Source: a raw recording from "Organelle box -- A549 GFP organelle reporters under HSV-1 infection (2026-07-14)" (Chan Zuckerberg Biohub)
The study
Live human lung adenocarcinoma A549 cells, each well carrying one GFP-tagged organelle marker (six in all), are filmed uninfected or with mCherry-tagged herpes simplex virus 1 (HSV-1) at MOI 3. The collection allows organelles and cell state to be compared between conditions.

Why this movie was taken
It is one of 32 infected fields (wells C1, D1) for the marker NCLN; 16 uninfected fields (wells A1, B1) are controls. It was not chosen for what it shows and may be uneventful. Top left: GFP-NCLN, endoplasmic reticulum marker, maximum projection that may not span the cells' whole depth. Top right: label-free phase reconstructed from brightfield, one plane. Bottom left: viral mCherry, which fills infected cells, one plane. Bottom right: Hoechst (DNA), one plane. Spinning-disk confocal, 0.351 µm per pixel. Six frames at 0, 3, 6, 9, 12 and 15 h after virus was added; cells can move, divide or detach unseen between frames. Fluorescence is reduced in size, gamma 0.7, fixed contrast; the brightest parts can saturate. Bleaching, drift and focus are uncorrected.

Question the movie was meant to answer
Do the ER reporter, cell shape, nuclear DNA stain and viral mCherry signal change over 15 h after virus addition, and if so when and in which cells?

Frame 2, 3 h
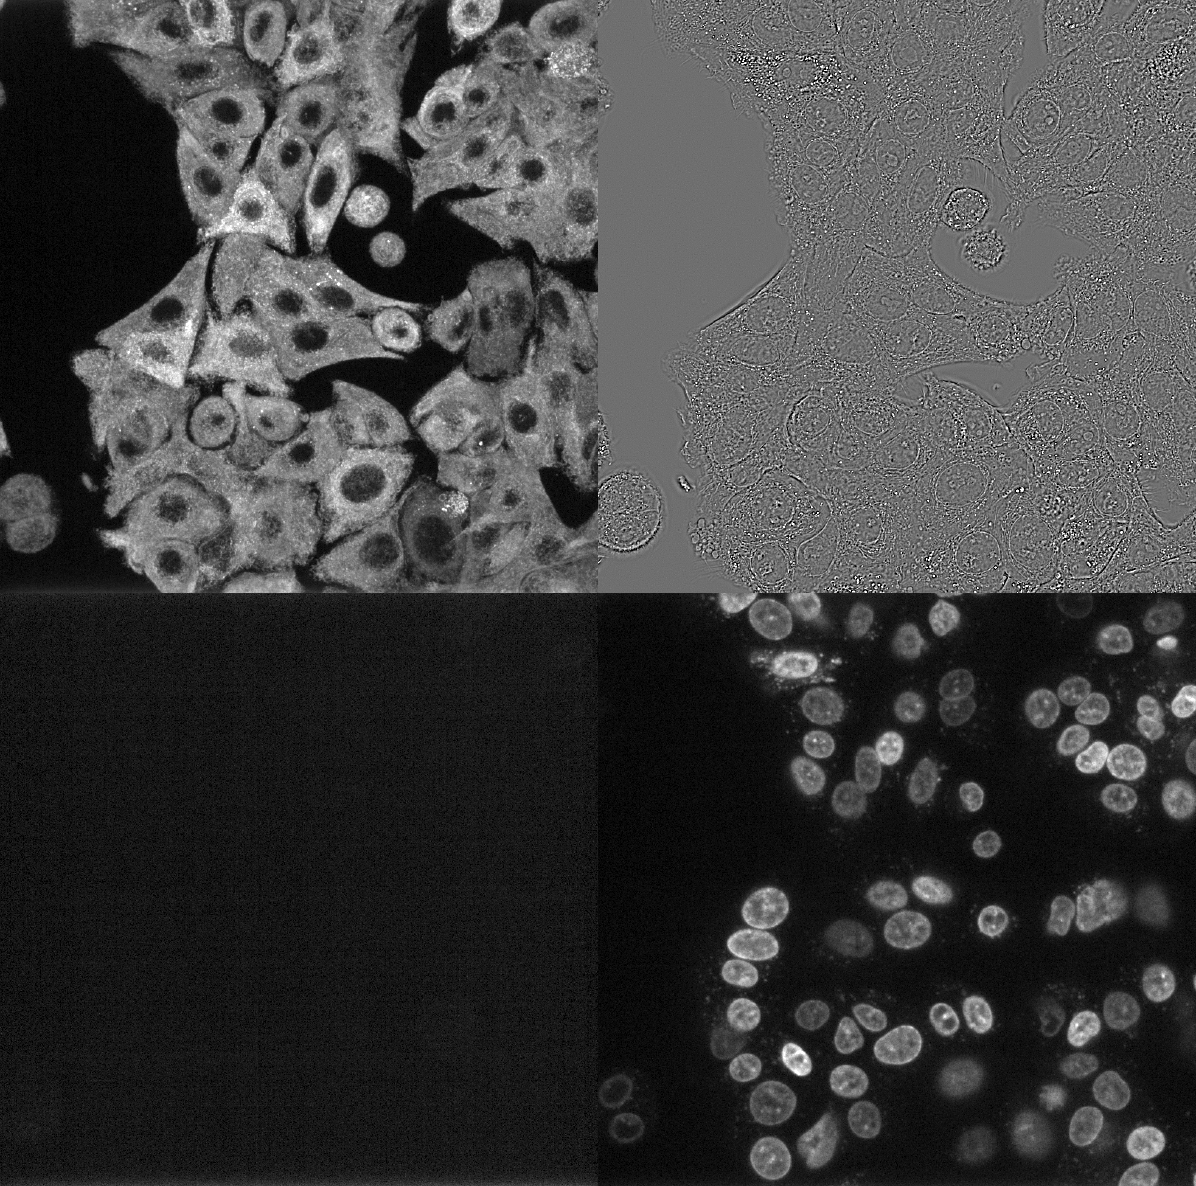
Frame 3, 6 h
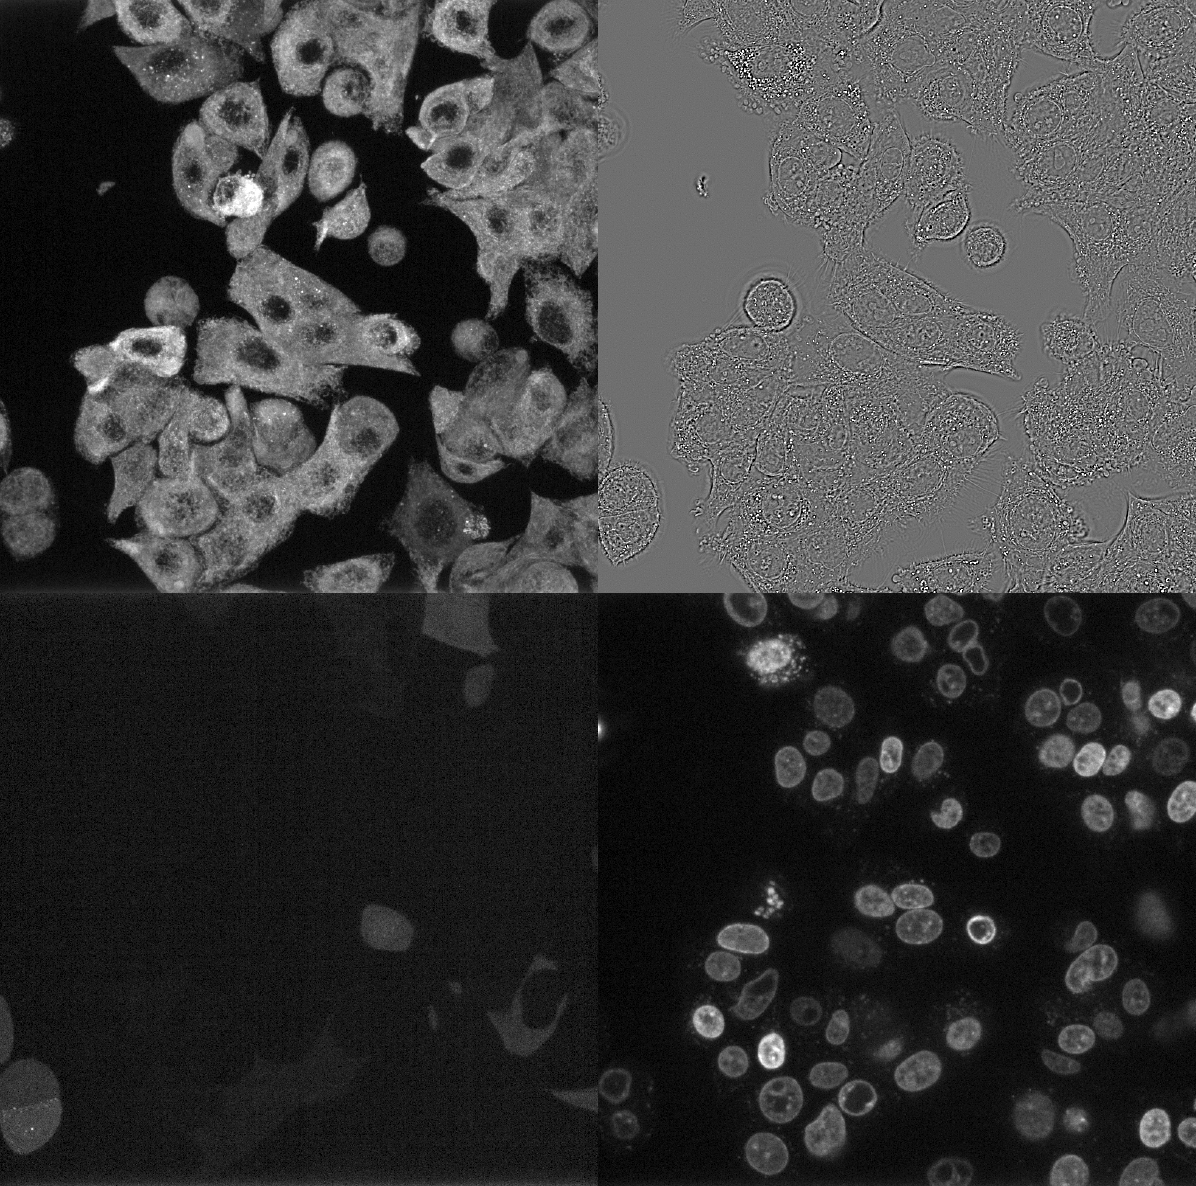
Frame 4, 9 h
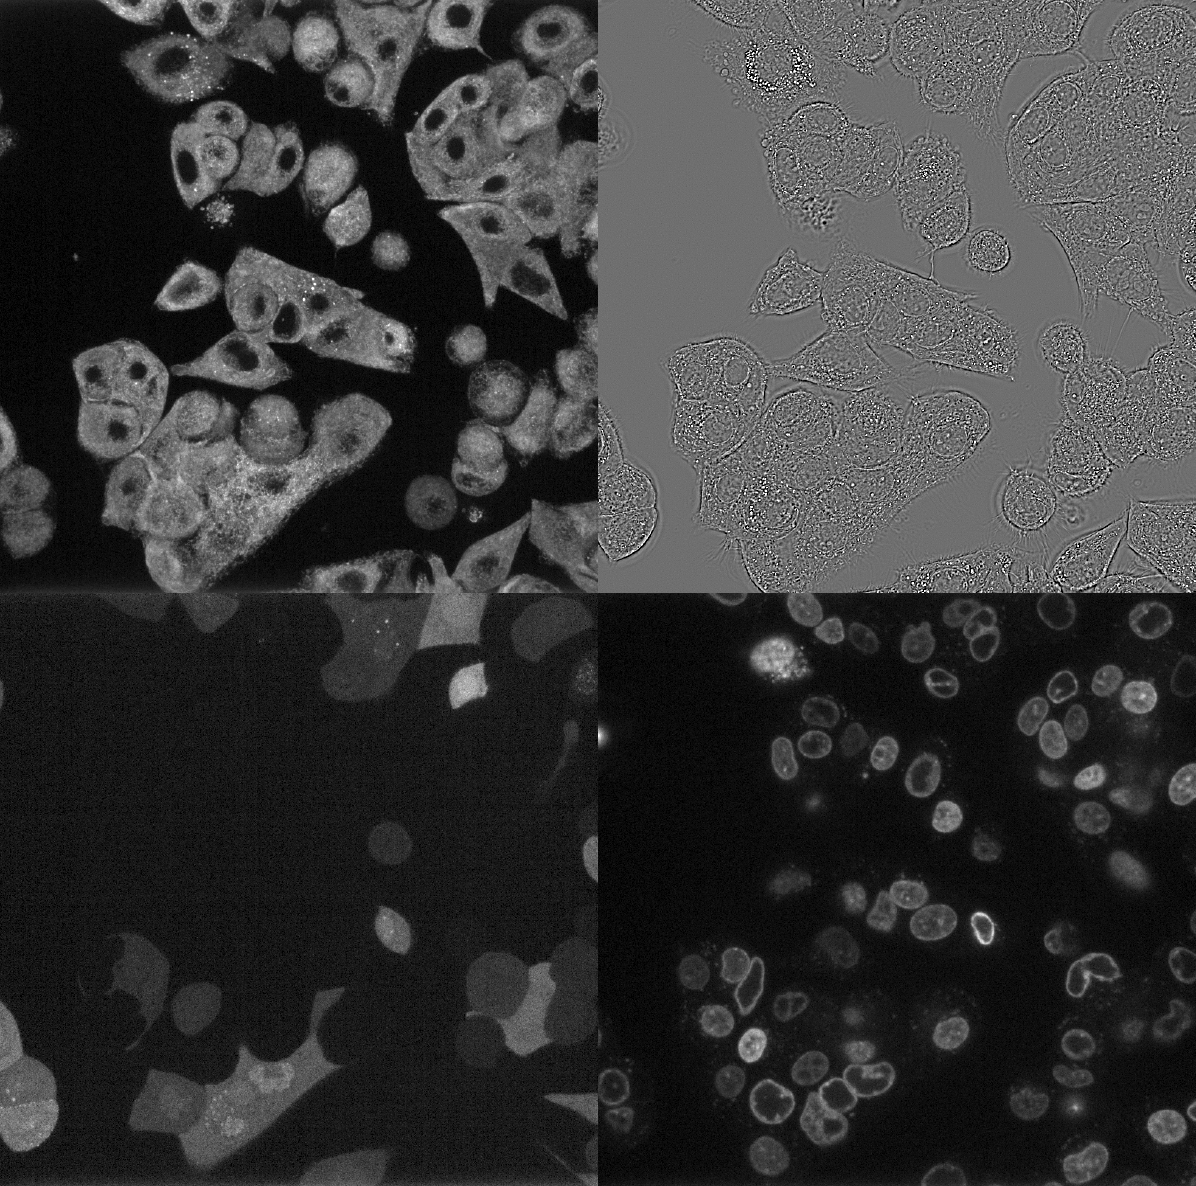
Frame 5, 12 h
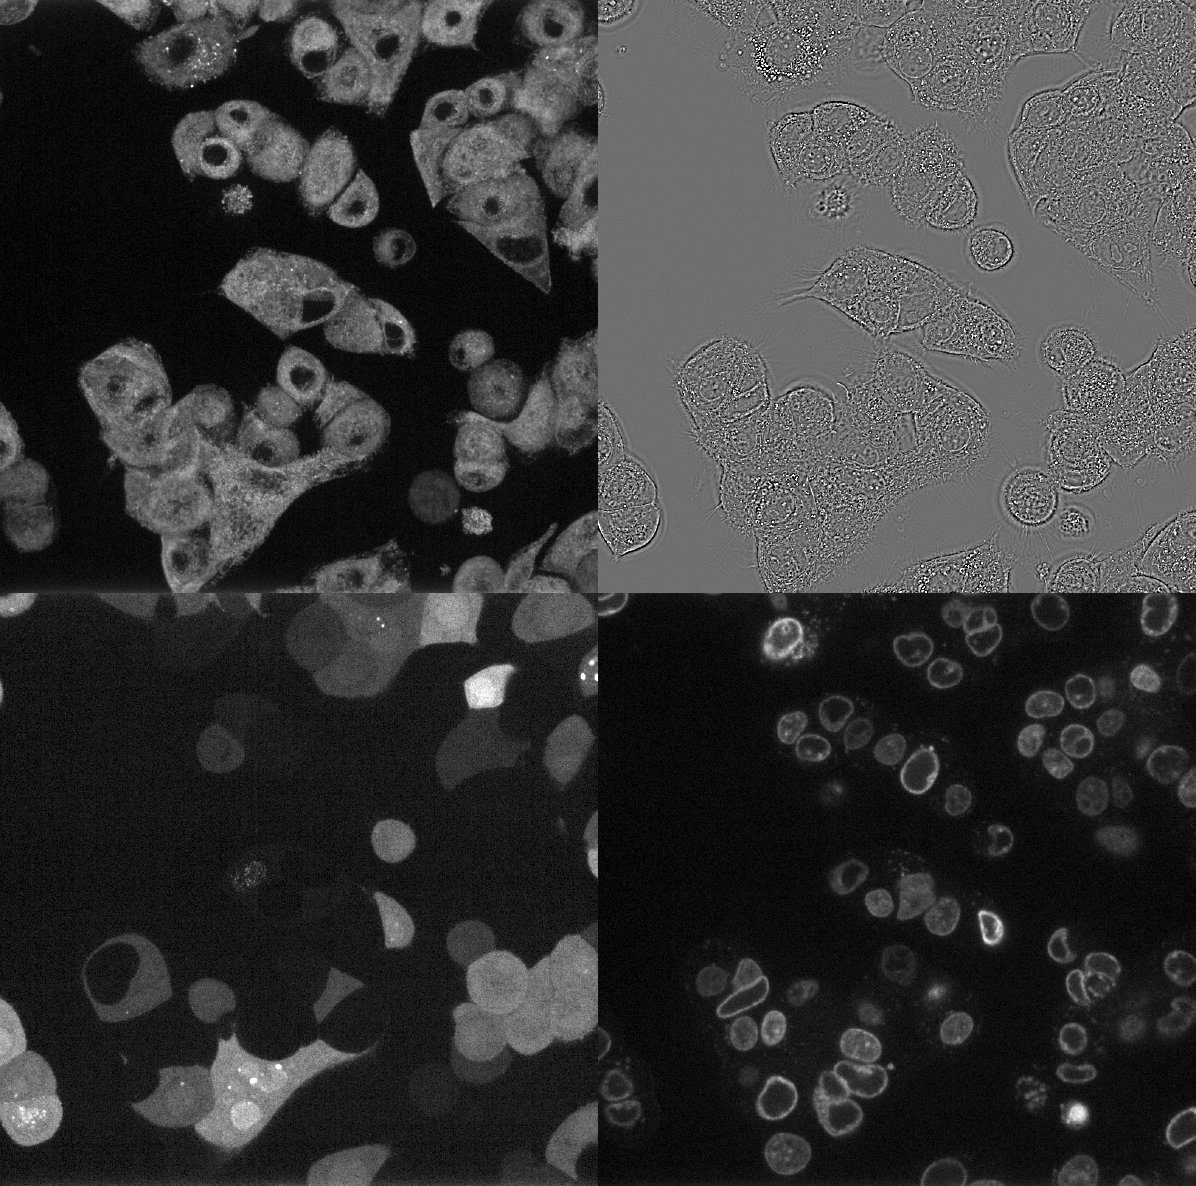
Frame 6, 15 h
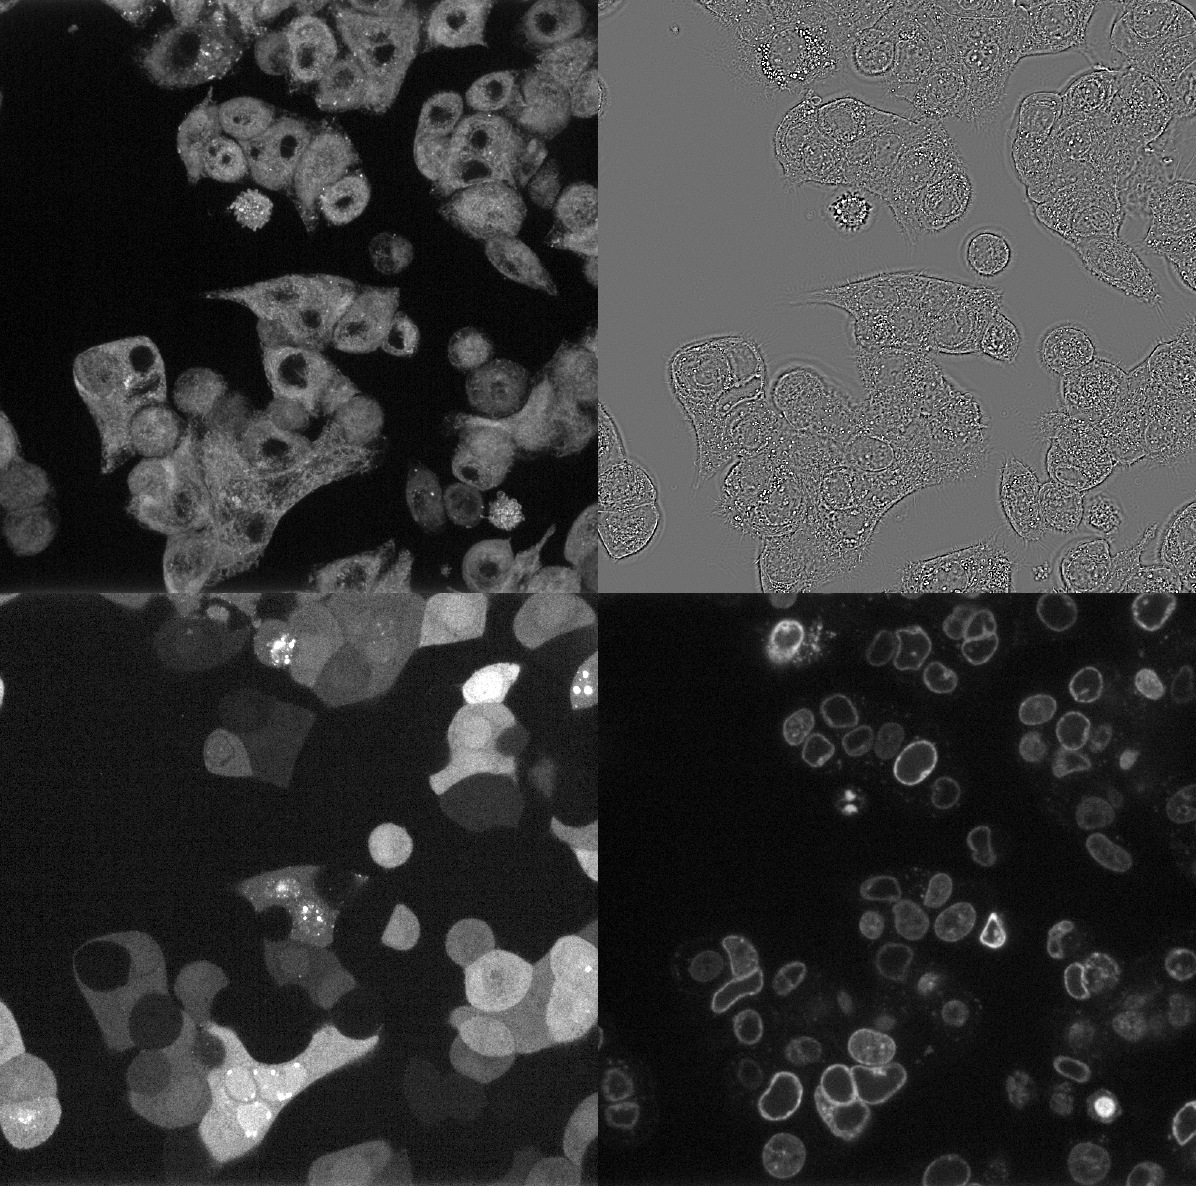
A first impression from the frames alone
Retraction is broad and early while viral reporter onset is staggered. Seen: between 3 and 6 h cells contract and open gaps across most islands, and cover drops from about 72% to 62% (notes). Only about one nucleus in seven is then in an mCherry-positive cell, whereas positivity keeps spreading until 15 h. Most shrinkage is over by 12 h. Inference: a field-wide shape response with a different time course from viral protein could be triggered by virus entry, incoming tegument proteins, a secreted factor or early viral genes, rather than by the late protein load. Infection of reporter-negative cells remains possible at MOI 3.

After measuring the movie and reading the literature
Cells pull in before the virus reporter shows
In four herpes-infected fields, some cells pulled in between about 3 and 6 hours while still lacking the virus's red marker, and most of those cells turned red later, so the simplest reading is that the marker lags behind infections already under way.

What is missing comes first. No immediate-early marker, inactivated virus or virus-free inoculum was filmed, and frames are 3 h apart, so the cause of retraction is untested. A field-stratified test of graded shrinkage against reporter onset did not reach significance (p=0.14).

What is seen is clear. HSV-1-infected A549 fields lose cell cover early: in this field 75% at 3 h, 62% at 6 h, 46% at 12 h, then no more loss. All four infected fields opened, from two wells, drop at 3-6 h; neither uninfected field does. Phase texture in most vacated pixels falls far towards bare substrate, so cells withdrew, though 28-41% of those pixels keep more texture than expected and a coarse phase mask shows little change. At 6 h, 18% of nuclei in the main field are in mCherry-positive cells, against 86% at 15 h.

Individual cells are more mixed than "whole field" suggests. Among tracked cells still reporter-negative at 6 h, 23 of 65 had shrunk by more than 15%, against 3 of 56 controls; in the main movie 7 of 22 did and the median cell did not change. Only about half of infected nuclei could be followed to 15 h.

The best reading is that the reporter lags. Of those 23 cells, 19 turn red by 15 h. Among 46 cells that became positive with complete areas, shrinkage was first seen before the reporter in 25, with it in 7, after it in 2 and never in 12. Early shrinkage was commonest in cells turning red soonest: 10/14 at 9 h, 6/16 at 12 h, 3/13 at 15 h, 4/22 never. That order rests on a cut-off chosen afterwards; rank correlation and local cover do not show it. Dimmer Hoechst in reporter-negative nuclei fits early infection but already differs slightly at 3 h and is nearly absent as a 3-6 h change in one field.

Two rivals stay open. Infected fields fail to gain cover in the first 3 h as controls do, so entry or inoculum effects are possible. Cells never red by 15 h also shrink later, 16 of 23 at 12 h versus 12 of 54 controls; bystander signalling, abortive infection or a reporter missed in its single plane would explain this. Calling mCherry a late protein load is unsupported, as its promoter is not stated.

There is no source paper. The nearest opened work, PMC7948757, already shows cytoskeletal change before a late mCherry label and rounding around its appearance. New here are only A549 timing and counts.

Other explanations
Secreted factor or other bystander effect: about 0.15. For: cover more than 20 µm from mCherry falls 6-17% at 3-6 h in infected fields (controls gain 3-4%); cells never positive by 15 h are below 0.85 of their 3 h area at 12 h in 16 of 23 (strict 9 of 13) vs 12 of 54 controls. Against: at 3-6 h never-positive cells are not clearly different from controls, 4/22 vs 3/56, p=0.09 (strict 1/12, p=0.55).
Entry, incoming tegument or inoculum/medium: about 0.10. For: controls gain cover in the first 3 h (0.59 to 0.65; 0.73 to 0.77) while infected fields change by +0.01, +0.02, -0.04 and -0.02, so a spreading defect may exist by 3 h; nuclei also differ slightly by then. Against: the marked fall comes after 3 h in three of four fields. Mock treatment is not described.
Pull or lost contacts from infected neighbours: about 0.05 as sole cause. Against: far areas lose as much as near in D1_13; for it: near areas lose more in C1_5 (-21% vs -9%) and D1_8 (-20% vs -14%).
Display, projection or mask artefact: about 0.02 as main cause. Controls dim too while cover rises. A maximum projection missing cell tops could shrink areas of tall cells, and the single-plane mCherry can miss positive cells; both are untested.

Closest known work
Nearest: PMC7948757 (opened, passages): HSV-1 with ICP0 and gC reporters, MOI 3; stage varies widely between cells; stress-fibre changes begin at stage 2, before gC-mCherry appears in stage 3, when cells usually start to round. Same: shape-related change near or before a late reporter, asynchronous infection. Differs: HFF cells where the passage names them, no cover or tracked area. Left as new: only counts and timing of area loss relative to this reporter in A549.
PMC5671993 (opened, passages): at MOI 5, onset of a CMV-promoter mCherry varies by more than 3 h between cells; no shape timing in passages read.
PMC6570482 (opened, passages): nearly all exposed fibroblasts have some viral transcripts, including ICP4-negative ones; shape timing not seen.
PMC10374626 (opened, passages): infection alters infected cells and neighbours; more advanced cells smaller and rounder; fixed cells. Closest to the bystander rival.
PMC5215335 (opened, passages): loss of pUL7-pUL51 speeds rounding; differs in using mutants.
PMC6249643 (opened, passages): label-free imaging of HSV-1 in HeLa; no reporter alignment in passages read.
PMC5676043 (opened, passages): viral expression depends on cell state; no contraction timing in passages read.
PMC11496782 (opened, passages): concerns JEV, not HSV.

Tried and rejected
Coarse phase cover: halo blunts change; it went against the reading and is reported, with lost-pixel texture used instead. First registration counted shifts twice; its drift and late near/far values are discarded. Local cover within 38 px separates infected from control (p=3e-11) but does not order cells by onset. Fraction of reporter-negative nuclei with rim/core above 1.1 is little different at 6 h (3-8% vs 2-7%). First tracking split by field gave mixed results: cells positive at 9 h had 3-6 h area ratios 0.84, 0.66 and 1.39 in D1_13, C1_5 and D1_8. Tracking is incomplete: 121 of 251 infected nuclei followed from 3 to 15 h vs 91 of 107 in controls, so strongly moving or detached cells are under-counted. No paper aligning A549 area to HSV-1 reporter onset turned up in searches.

